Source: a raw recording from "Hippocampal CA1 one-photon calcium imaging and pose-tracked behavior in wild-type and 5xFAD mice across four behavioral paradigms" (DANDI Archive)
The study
An open dataset of 201 sessions from 47 mice in three open-field versions and a contextual fear task, some with 5xFAD mice or MK-801, made for asking how CA1 cells represent place, movement, objects and context.

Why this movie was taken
It is one recording of many, not chosen for its content. A wild-type male, 6 months old, freely explores a 44 x 44 cm arena with four fixed objects, day 3 of 4. Dorsal CA1 is filmed through a GRIN lens with a head-mounted miniscope; GCaMP6s brightens as calcium rises in active neurons. Left: fluorescence. Right: local dF/F above each pixel's 30th percentile, diffuse background removed, black 0 to white +11.6%, so field-wide changes show only on the left. The 59.43 s clip starts 82 s into the session; 178 frames, each averaging 10 (about 0.33 s), so fast events are blurred. Pixels 2.22 µm. Motion-corrected by the authors; lossy compression leaves blocky texture; bleaching not corrected. Scored behaviour: object 3 at 8.1-8.8 s, object 4 at 26.8-27.5 s, rearing 58.3-59.1 s; in a corner 33.0-45.6, 53.9-58.4 and 59.3-59.4 s, otherwise mostly by the wall; fastest 2 s bins (8-10 cm/s) at 0-2 and 30-32 s.

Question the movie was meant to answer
Which CA1 cells change their calcium signal, when and where in the field, and does this relate to the mouse's position, speed or object visits?

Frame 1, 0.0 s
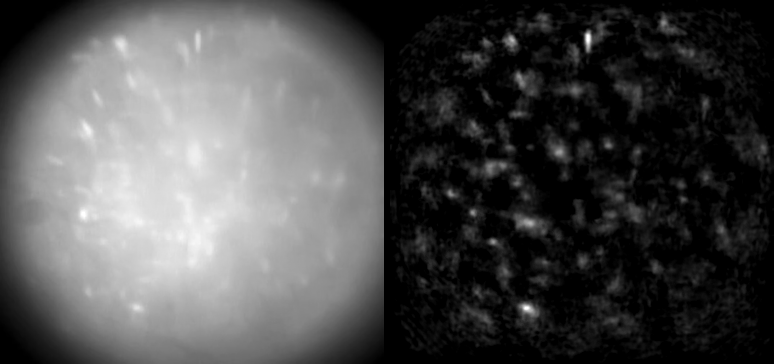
The tissue is dorsal CA1, whose pyramidal cells lie in a thin, dense layer beneath the lens. Excitation from CA3 and entorhinal cortex drives these cells, while local interneurons keep most of them silent at any moment. When a pyramidal cell fires, particularly in bursts, calcium enters through voltage-gated channels and GCaMP6s brightens, then fades over a second or more, so each signal is a delayed, smoothed trace of spiking. In other CA1 recordings many pyramidal cells are place cells, each firing in part of an arena; this recording asks whether activity here follows position, speed or object visits.

At the start the mouse is in one of its fastest stretches, and the population is sparsely active. Two small sources stand out in dF/F, a narrow one near one rim and a compact one toward the opposite rim, with dimmer cell-sized spots scattered between them; these are probably somata holding calcium from recent firing. Broader, softer patches are more likely cells or neuropil out of focus. Several cells along one flank are bright in raw fluorescence but weak in dF/F, so they sit near their own baseline, perhaps with high indicator expression. One frame cannot show which signals are rising or falling, or link any to running.

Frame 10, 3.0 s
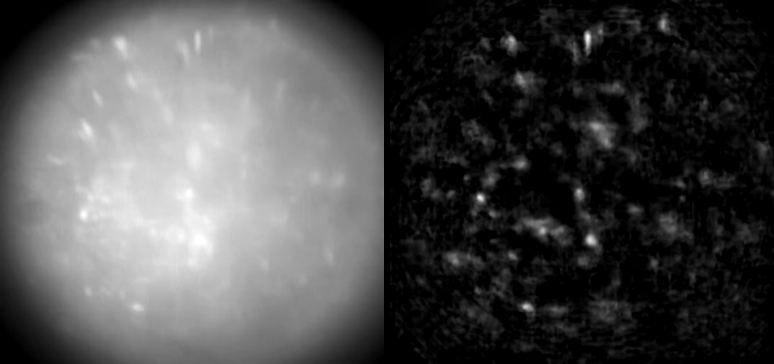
A new small set of CA1 cells becomes active while some of the earlier set fades, so the active group is partly replaced within three seconds. One compact soma on the flank brightens between 1.3 and 2.0 s and stays bright. A second, near the field centre, appears by 2.7 s and strengthens by 3.0 s, when a neighbour just above it also lights up. Their quick rise probably reflects bursts of spikes. A broad patch that grows from 2.7 s, faintly visible in raw fluorescence too, is more likely out-of-focus cells or neuropil.

Meanwhile a soft central source fades by about 2 s and the compact rim cell dims gradually, as expected when calcium is cleared and GCaMP6s unbinds it. The narrow rim source barely declines, so it probably reflects repeated firing or a raised baseline rather than one earlier burst, as I first suggested. The new signals emerge around the end of the fast run; changing position could recruit them, but one passage cannot separate place from speed.

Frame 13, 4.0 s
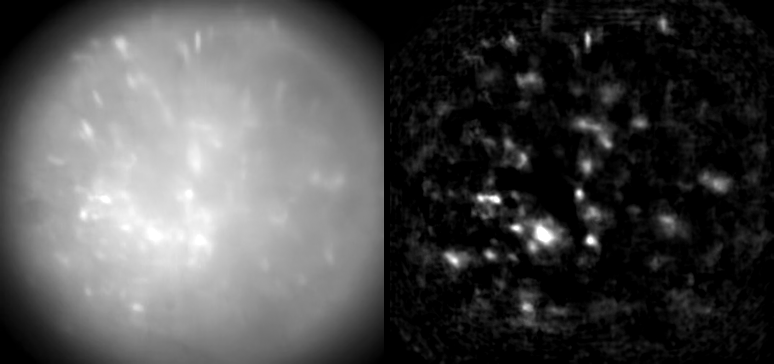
Several CA1 cells now raise their calcium within the same second, so the active group grows rather than simply turning over. The strongest response, between the flank and the field centre, climbs from 3.4 s, is intense by 3.7 s and also shows in raw fluorescence. Climbing over successive frames, it probably reflects a train of spikes or bursts. Its compact core suggests that the soft patch there at 3.0 s was at least partly a cell starting to respond, not just out-of-focus haze; the halo may be scattered light, neuropil or neighbours.

A second small source lights up beside the flank soma and outshines it by 4.0 s. A cell farther out and small sources near the strongest one strengthen too, as does a softer source across the field, while the narrow rim source weakens. Shared excitatory drive or a synchronous network event could recruit these cells together. No object visit is scored here and the fastest bin has ended, so neither readily explains the rise; position still could.

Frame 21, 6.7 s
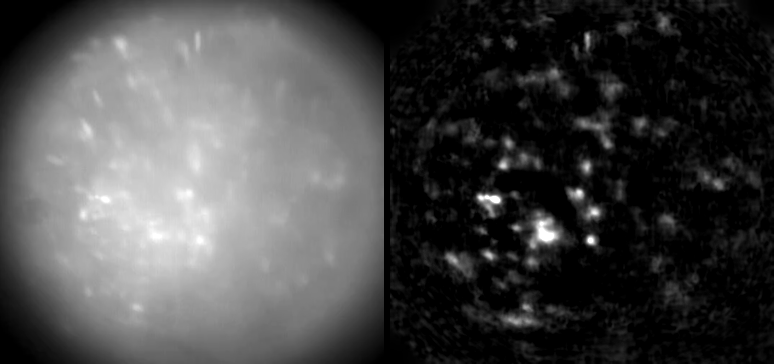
The CA1 active group now splits: some cells hold their calcium high while others decay and a few new ones join. The strongest source not only stays intense for nearly three seconds but keeps climbing in raw fluorescence to 6.7 s, which indicator decay after one early burst cannot produce, so its cell probably keeps firing or a close neighbour adds to it. By 6.7 s its core has shrunk slightly and a lobe beside it stands out, perhaps a neighbouring cell becoming active. The flank pair also stays bright.

The outer flank cell and the soft source across the field fade gradually, as expected once firing stops and calcium is cleared. From 6.4 s a small soma appears beside a dimming neighbour, and another beside the central source, which makes turnover clear again. The decays differ between cells, but the rises of the previous seconds were clustered within about 1.3 s. They were therefore coordinated, yet too spread out for one brief synchronous burst. Diffuse raw fluorescence also declines, possibly reflecting less neuropil or out-of-focus activity. No object visit is scored yet; the mouse's changing position could drive the turnover, but this is untested here.

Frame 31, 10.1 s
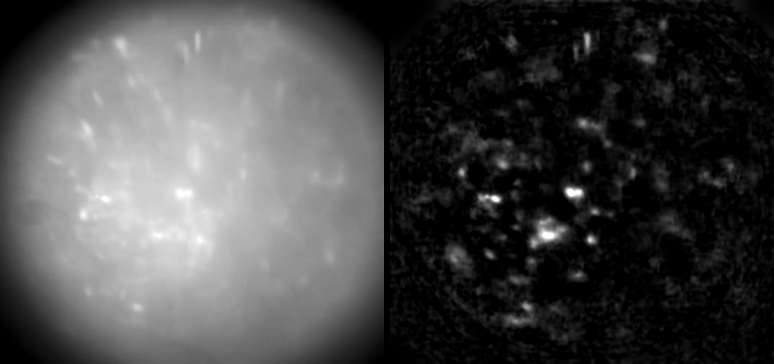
One central CA1 pair becomes strongly active while much of the earlier group winds down. One of its two touching lobes is the soma that lit up near the centre at 3.0 s and had partly faded; it brightens again by 7.4 s. The other is new, first faint at 6.4 s and intense by 7.7 s, so these are probably adjacent somata that differ in onset by over three seconds. Both stand out in raw fluorescence too and remain high to 10.1 s, which suggests repeated bursts or continued firing rather than one brief burst.

The strongest source dims slowly while its side lobes persist, supporting several overlapping cells with different time courses. One member of the flank pair fades more than the other, and the somata beside the central pair decline as calcium clears. An isolated soma across the centre switches on between 7.4 and 8.1 s and stays moderately bright, and a weak source appears below the central pair by about 8.4 s.

The mouse visits object 3 at 8.1-8.8 s, but the central pair and the isolated soma brightened beforehand, so contact did not trigger them. Approach or location remains possible; the weaker lower source coincides with the visit, but once is not evidence of object coding.

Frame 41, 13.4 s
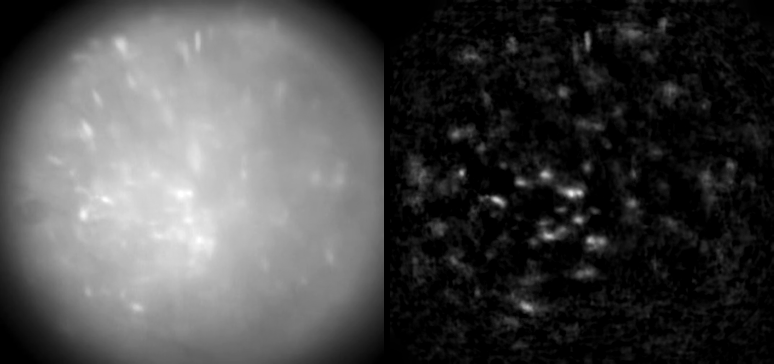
The CA1 group that dominated earlier is winding down while weaker neighbours take over, so activity passes to other cells within the same patch. The central pair holds its plateau to about 11.4 s, then dims unevenly: the lobe active since 3 s loses more than its partner in dF/F, which supports two cells. The strongest source fades over the whole interval and separates into smaller lobes, which supports several overlapping cells. These falls may mean that firing is tapering off, but slow indicator decay could contribute: few sources in this mouse lose half their signal in under about 2 s, near the 1.8 s reported for virally expressed GCaMP6s in mouse cortex (PMC4177405).

New cells join at different times: a soma between these two sources by 10.7 s, one between the flank and the central pair at 12.8 s, then another close by and a neighbour beside the lower soma by 13.4 s. This staggering argues against one synchronous event. The late recruits appear over four seconds after the object 3 visit, so they are unlikely to be direct contact responses; the mouse moves a little faster here (4-5 cm/s), so changing position remains possible but untested. One flank soma stays active throughout.

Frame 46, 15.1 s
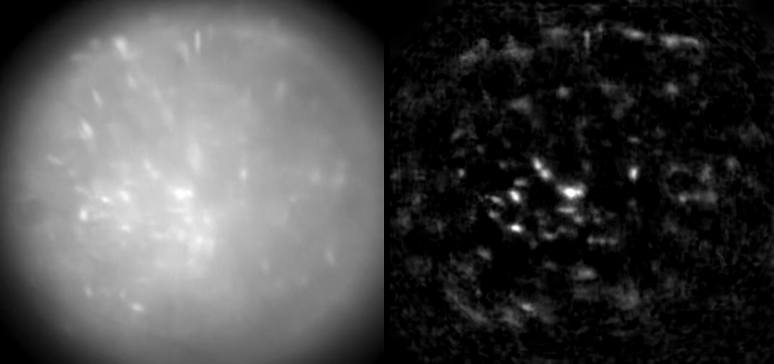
A further set of CA1 cells becomes active while neighbouring signals below it decline, so the active group is reorganised within about a second. The isolated soma across the centre, moderately bright since about 8 s, nearly triples in dF/F between 13.4 and 14.4 s and stays bright, suggesting a fresh burst, perhaps with continued firing. At the same time, a second lobe lights up against one of the central patch's small sources, probably an adjacent cell, and both strengthen to 14.8 s. Two compact sources toward the flank follow from 14.4 s, while the two-lobed central source brightens again, also in raw fluorescence. The clustered cells below it fade, as does an elongated cell toward the flank.

These closely timed rises could reflect shared input as the mouse changes position. Curved bands appear along the field edge at the same time, but the tissue moves by only about half a micrometre and cells stay equally sharp, so a tissue or focus shift explains little of the synchrony. No object visit or fast run is scored here, so neither readily explains the switch.

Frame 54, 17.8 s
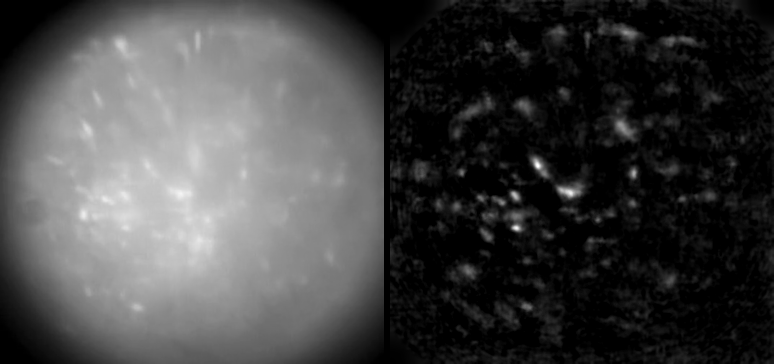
The CA1 set recruited around 14-15 s keeps much of its calcium but no longer changes as a unit. In the two-lobed pair above the central source, both lobes dim slightly to 16.1 s, then the outer one strengthens to 17.8 s while its partner lags, which supports two adjacent cells with separate firing. The central source gradually loses its bright core and spreads into a curved shape, probably because its main cell fires less while overlapping neighbours or neuropil contribute more. The isolated soma across the centre and the compact flank sources also decline slowly, which fits either continued firing or slow indicator decay.

New signals are mostly soft: one toward the lower flank from about 16.8 s, a stronger one beyond the isolated soma by 17.5 s, and another between the flank sources at 17.8 s. These are probably out-of-focus cells or local neuropil. Diffuse raw fluorescence falls after 15.4 s, consistent with less background activity. The edge bands persist, but cells stay equally sharp, so a lasting focus shift is unlikely to explain these changes. No scored event accompanies this turnover.

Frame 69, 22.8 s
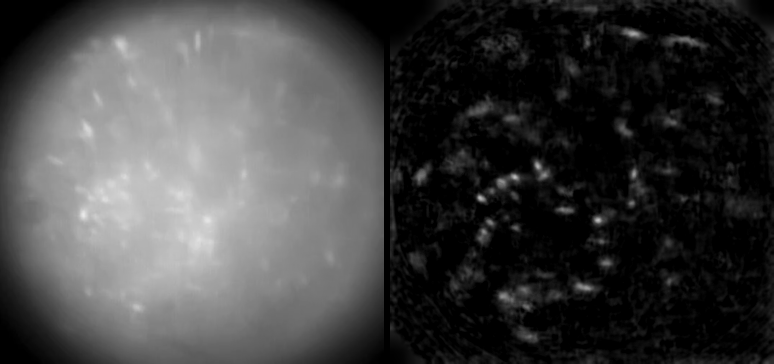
The active CA1 group moves outward from the centre, as the long-active central cells wind down and neighbours join in sequence. A narrow source below the central one appears by 18.8 s and strengthens to 20.1 s. It outlasts the central source, which fades by 22.8 s, so this is probably a separate, adjacent cell. Two sources farther below rise from 18.8 s, the lower peaking near 20.1 s and then decaying over seconds, as expected once firing slackens.

Toward the flank, a row of small somata strengthens between 20.1 and 21.2 s, and a softer pair below it flares by 21.2 s, then dims. The row's end cell joins at about 22.5 s; it is the flank soma that first rose at 1.3-2.0 s, so at least one early cell is re-engaged rather than replaced. The isolated soma rebrightens at 21.2 s with a new neighbour. A soft band in the lower field emerges by 21.8 s and gains compact cores by 22.8 s, probably partly defocused cells.

The resulting ring of activity need not be an anatomical circuit, because removing a broad central glow could darken its middle. No object visit or fast run accompanies this staggered turnover; changing position remains untested.

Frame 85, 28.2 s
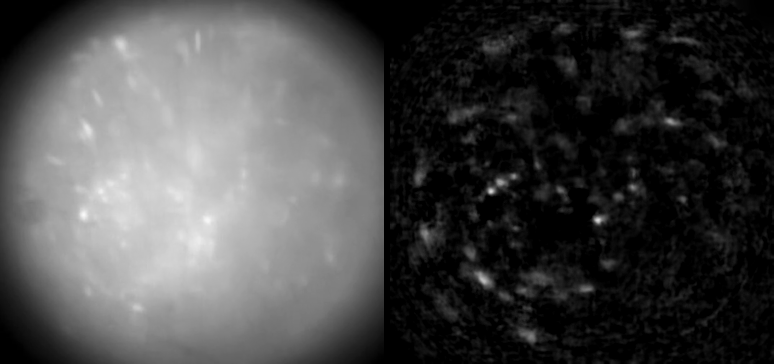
Activity returns to CA1 cells nearer the centre, so the outward shift I described at 22.8 s was a passing pattern rather than a continuing spread. By 24.5 s, one soma in the flank row and another just above the narrow central source flare together, both visible in raw fluorescence, then fade over seconds, probably as bursts give way to weaker firing. Within the row the lead passes from the end cell at 23.8 s to its middle neighbour, and by 28.2 s a cell between them is as bright, so adjacent cells fire on separate schedules.

An elongated lower-flank source rises by 25.5 s and persists. A compact soma across the dim centre strengthens by 26.5 s and stays bright, while a source farther out peaks around then and declines. These rises precede the object 4 visit at 26.8-27.5 s, so contact did not start them; approach or location might have. No strong new source appears during the visit itself.

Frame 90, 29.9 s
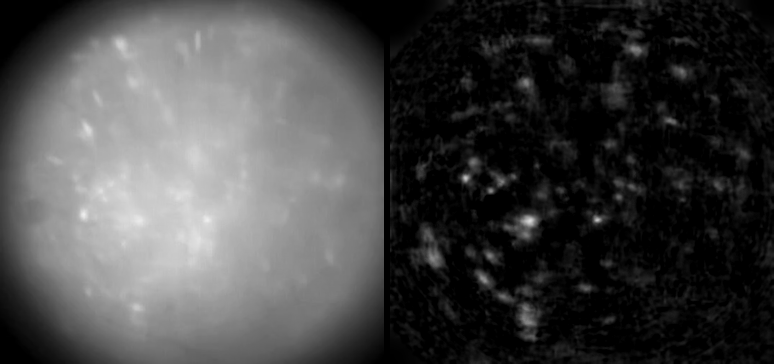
A new group of CA1 cells becomes active near the centre and toward the flank while the previously leading flank row winds down. Calcium first rises as a soft patch at 28.5 s in the dark area below the row. By 28.9 s the patch has two lobes, and one lobe becomes a bright core at 29.2-29.5 s, also visible in raw fluorescence. This stepwise rise over about a second suggests one cell firing a train of spikes, with neighbours or neuropil supplying the halo.

A soma beyond the end of the row appears at 29.2 s and strengthens as the row dims, with a softer neighbour following by 29.9 s. The compact soma across the centre fades slightly, and small sources emerge on the far side. The outer-flank and lower-edge patches also brighten, but streaks there suggest a slight tissue shift may contribute.

The central rise begins a second after the object 4 visit ends and before the 30-32 s fast bin, so departure, changing position or the start of acceleration could all be involved.

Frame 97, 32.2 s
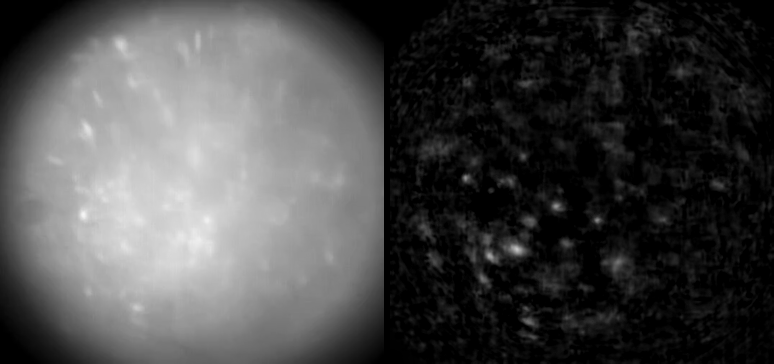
The active CA1 group turns over again during the fast run, as the central cell winds down and a few others take over. The central cell holds its calcium to about 30.6 s, then dims steadily and loses its halo, as expected when firing slackens and calcium is cleared. Its signal rose before the 30-32 s bin and falls within it, so sustained running speed alone is unlikely to drive it.

Below it toward the flank, one soma strengthens to 31.6 s, then weakens as a separate neighbour on its central side appears by 31.9 s and dominates at 32.2 s. A compact soma above the fading cell also sharpens at 32.2 s, probably from a fresh burst. Such staggered handovers would suit place cells along a path, but one pass cannot test that.

Outer-flank, lower-edge and far-side signals dim together while diffuse raw fluorescence stays high, so changing background or a slight focus shift may exaggerate that shared decline.

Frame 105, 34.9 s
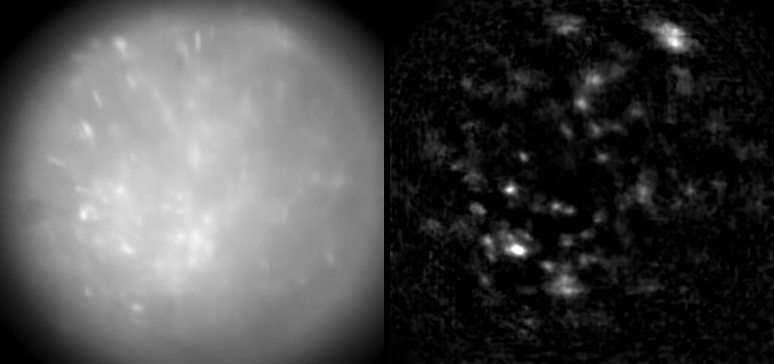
CA1 recruits a more widespread group as the mouse stops its fast run and enters a corner at 33.0 s. A soft source beyond the dim centre, away from the lower cluster, rises by 33.2 s. Several smaller neighbours follow by 33.6 s, and the one beside it sharpens by 33.9 s. They stay active to 34.9 s, so this is sustained firing or repeated bursts rather than one brief event. A patch at the far rim grows from 33.2 s and is intense by 34.6 s; its breadth suggests partly defocused cells, and a focus shift on stopping could add to it.

The soma that took over at 32.2 s brightens further and holds, so its firing outlasts the run. The compact soma above the former central cell peaks at 32.6 s, then dims as an adjacent lobe appears, probably a second cell. A flank soma strengthens from 33.9 s.

Corner location, slowing or rest-related network bursts could each explain this recruitment; its stagger over roughly a second argues against one synchronous burst.

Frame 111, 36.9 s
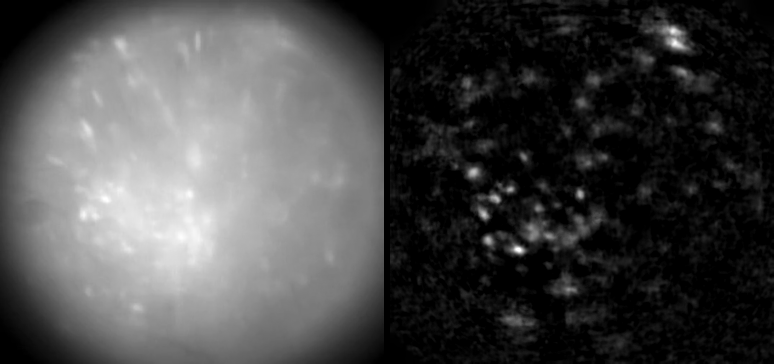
CA1 goes from slow turnover to abrupt local recruitment while the mouse stays in the corner. Until 36.3 s most cells change gradually: the soma that took over at 32.2 s slowly dims, the soft group beyond the centre weakens, and a soma farther out on the flank rises from about 35.3 s and stays active. Near the former central cell, the lead passes to an adjacent lobe on its flank side, probably another cell.

Then, between 36.6 and 36.9 s, several compact flank somata and one nearer the centre brighten almost together, while a broad patch fills the dark gap between them. Some of these sources are not new: the soma nearer the centre and one flank soma joined the first joint rise at 3.0-3.7 s, and the patch lies over the strongest source of that time. CA1 is therefore re-engaging part of an earlier group. Raw fluorescence rises by about 5% in this gap while the far side of the field dims slightly, so this is not just a background-subtraction effect. Shared excitatory drive to cells and neuropil is likely; in other work, quiet rest brings synchronous sharp-wave bursts. The mouse is nearly still (about 1 cm/s), but ripples are not recorded. Measured tissue movement is too small to explain the rise. Corner entry was almost four seconds earlier, so arrival alone does not explain the timing.

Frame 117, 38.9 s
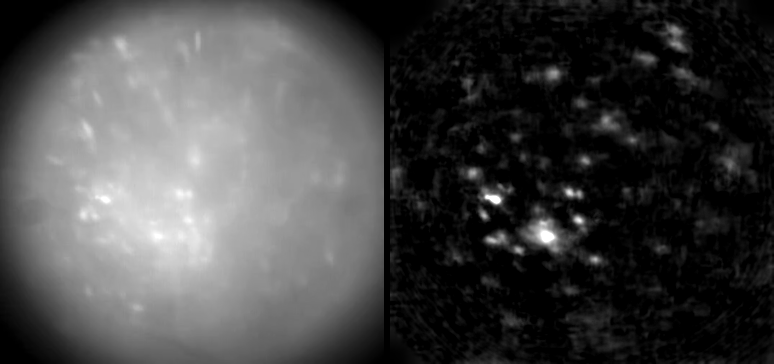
The broad recruitment seen at 36.9 s narrows to a few strongly active CA1 cells while the diffuse background weakens, and those cells largely repeat the group that led at 4-12 s. Within the broad patch, a compact core emerges by 37.3 s, sharpens at 37.6 s and is intense from 38.3 s, also in raw fluorescence. It lies where the strongest source lay earlier, so this is very probably the same cell, driven again by a train of spikes or repeated bursts. The flank soma that led with it before strengthens alongside it and holds. The central pair returns too, one lobe at 36.9 s and its partner from 37.9 s, the same order as at 3.0 and 6.7 s.

Meanwhile, the compact soma on the lower flank side fades, and the far-rim cells dim slowly. A soft source beyond the centre appears at 37.6 s and persists, and many other cells of the earlier group stay silent, so only a subgroup recurs. Shared inputs or mutual connections could bind these cells. Earlier the mouse was by the wall and passed object 3, whereas now it is almost still in a corner, so neither wall position, object contact nor speed is needed for their firing. Nearby positions or internally generated activity remain possible.

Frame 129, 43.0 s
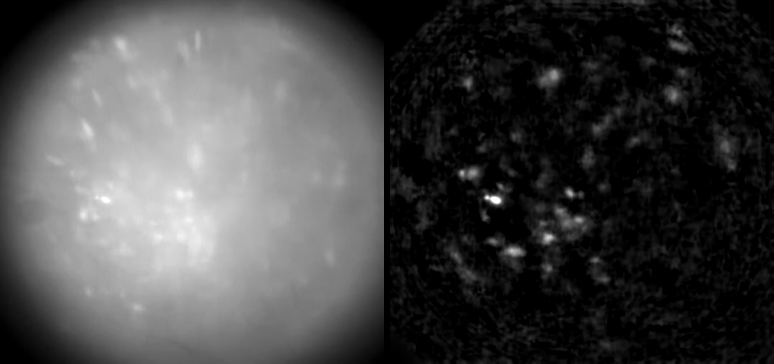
CA1 stays in local turnover during the corner stay, as the cell that led at 38.9 s winds down and its neighbours take over on different schedules. That cell holds its calcium to 39.6 s, then loses its halo and dims stepwise to 43.0 s. A decline over about three seconds may reflect tapering firing, but slow indicator decay could contribute. As it fades, an adjacent cell on its flank side strengthens from 40.3 s, peaks around 41 s and then weakens. This is the soma that took over at 32.2 s during the fast run, so it fires both running and nearly still. A pair farther out on the flank brightens and later dims. The compact flank soma stays intense throughout and keeps climbing in raw fluorescence to about 40.6 s, so its firing is probably sustained.

From 42.3 s, a soft patch spreads between the fading cell and the soma nearer the centre. Most of the raw rise there is shared with the rest of the field, so only a small local part is likely to come from neuropil or out-of-focus cells. The upper isolated soma also broadens and dims then, so a small focus shift may contribute. No scored behaviour changes, so corner occupancy alone explains neither the handover nor the new patch.

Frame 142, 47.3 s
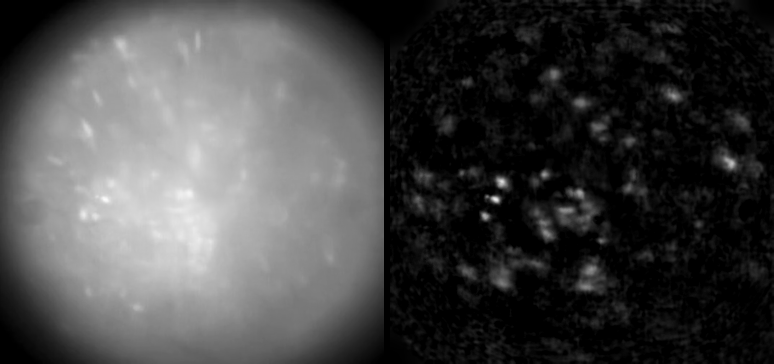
CA1 goes from slow decline in the corner to fresh, wider recruitment after the mouse leaves it at 45.6 s. Still in the corner, one soma between the flank and centre brightens by 43.6 s, then dims over seconds, as after a burst with weakening firing. A ring of soft sources beyond the centre peaks near 44.3 s and fades by 46 s, probably out-of-focus cells or neuropil. The soft patch from 43.0 s resolves into several small cores, so it was at least partly cells.

A far-side source strengthens from 46.0 s. The long-active flank soma weakens while one neighbour rises by 46.0 s and another joins at 47.3 s, when central and lower patches also expand. This is one of the most coordinated rises so far: many sources start within about half a second and almost none fall. Raw fluorescence rises slightly in the central patch against a dimming surround, and the tissue barely moves, so the event is neuronal rather than a shift. Shared excitatory input as location changes could explain it, though it comes over a second after corner exit. The flank soma outlasts corner occupancy and was also active at 4-12 s by the wall, so its firing does not simply track the corner.

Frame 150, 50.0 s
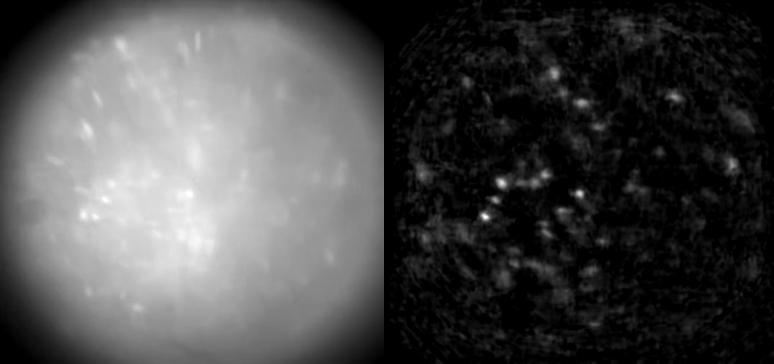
The broad recruitment after corner exit narrows to a few sustained CA1 cells as softer signals around them fade. By 47.7 s, a compact soma sharpens at the upper edge of the central patch, also in raw fluorescence, and the newest member of the flank trio strengthens. The compact soma is one lobe of the central pair, now in its third active period after those from 3 s and 36.9 s; its partner does not brighten with it. Both stay bright to 49.0 s and are still visible at 50.0 s, so they probably keep firing after a rapid burst. The trio's middle cell continues to dim between its brighter neighbours, which suggests separate firing schedules even in adjacent cells.

Two sources across the upper centre also brighten at 47.7 s, then decline over about two seconds. By 49.7 s, a link of small sources joins the upper flank soma to another nearer the centre, probably cells or neuropil becoming active between them.

The central and lower patches fade most between 49.0 and 49.7 s, just as diffuse raw fluorescence rises and edge bands appear. Background subtraction or a slight tissue shift may therefore exaggerate this loss. The mouse speeds up to about 7 cm/s in the 48-50 s bin. The cells brightened at 47.3-47.7 s, when the average was still 3 cm/s, so the onset of movement or a changing position could be involved.

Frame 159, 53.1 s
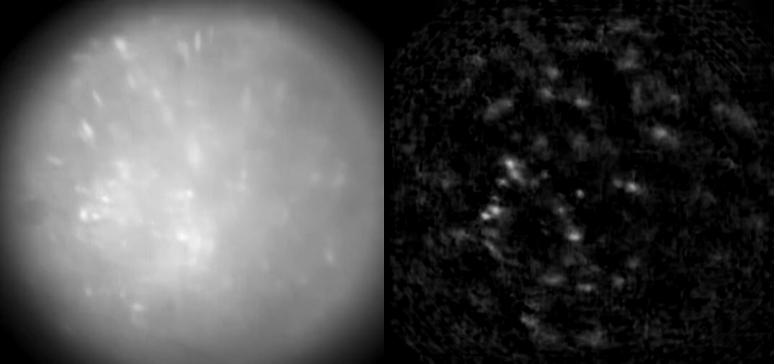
CA1 passes activity from the somata that dominated at 50.0 s to adjacent cells, slowly at first and then abruptly. The upper flank soma, its link of small sources and the compact soma near the centre dim over about three seconds, as expected when firing tapers off. A soft source just above the upper flank soma emerges by 51.0 s and strengthens as that soma fades. Across the centre, a faint source grows a bright core by 51.7 s and holds, so its cell probably keeps firing, with neuropil or neighbours adding the halo.

Between 52.4 and 53.1 s, recruitment quickens. The new upper flank source becomes an intense, elongated pair, the lower flank soma gains a partner, and a soma below the centre, barely visible at 52.4 s, flares, also in raw fluorescence. A far-side source joins, while the curved lower band weakens. Shared excitatory drive could cause this. It precedes corner entry at 53.9 s, so arrival did not trigger it, but approach remains possible.

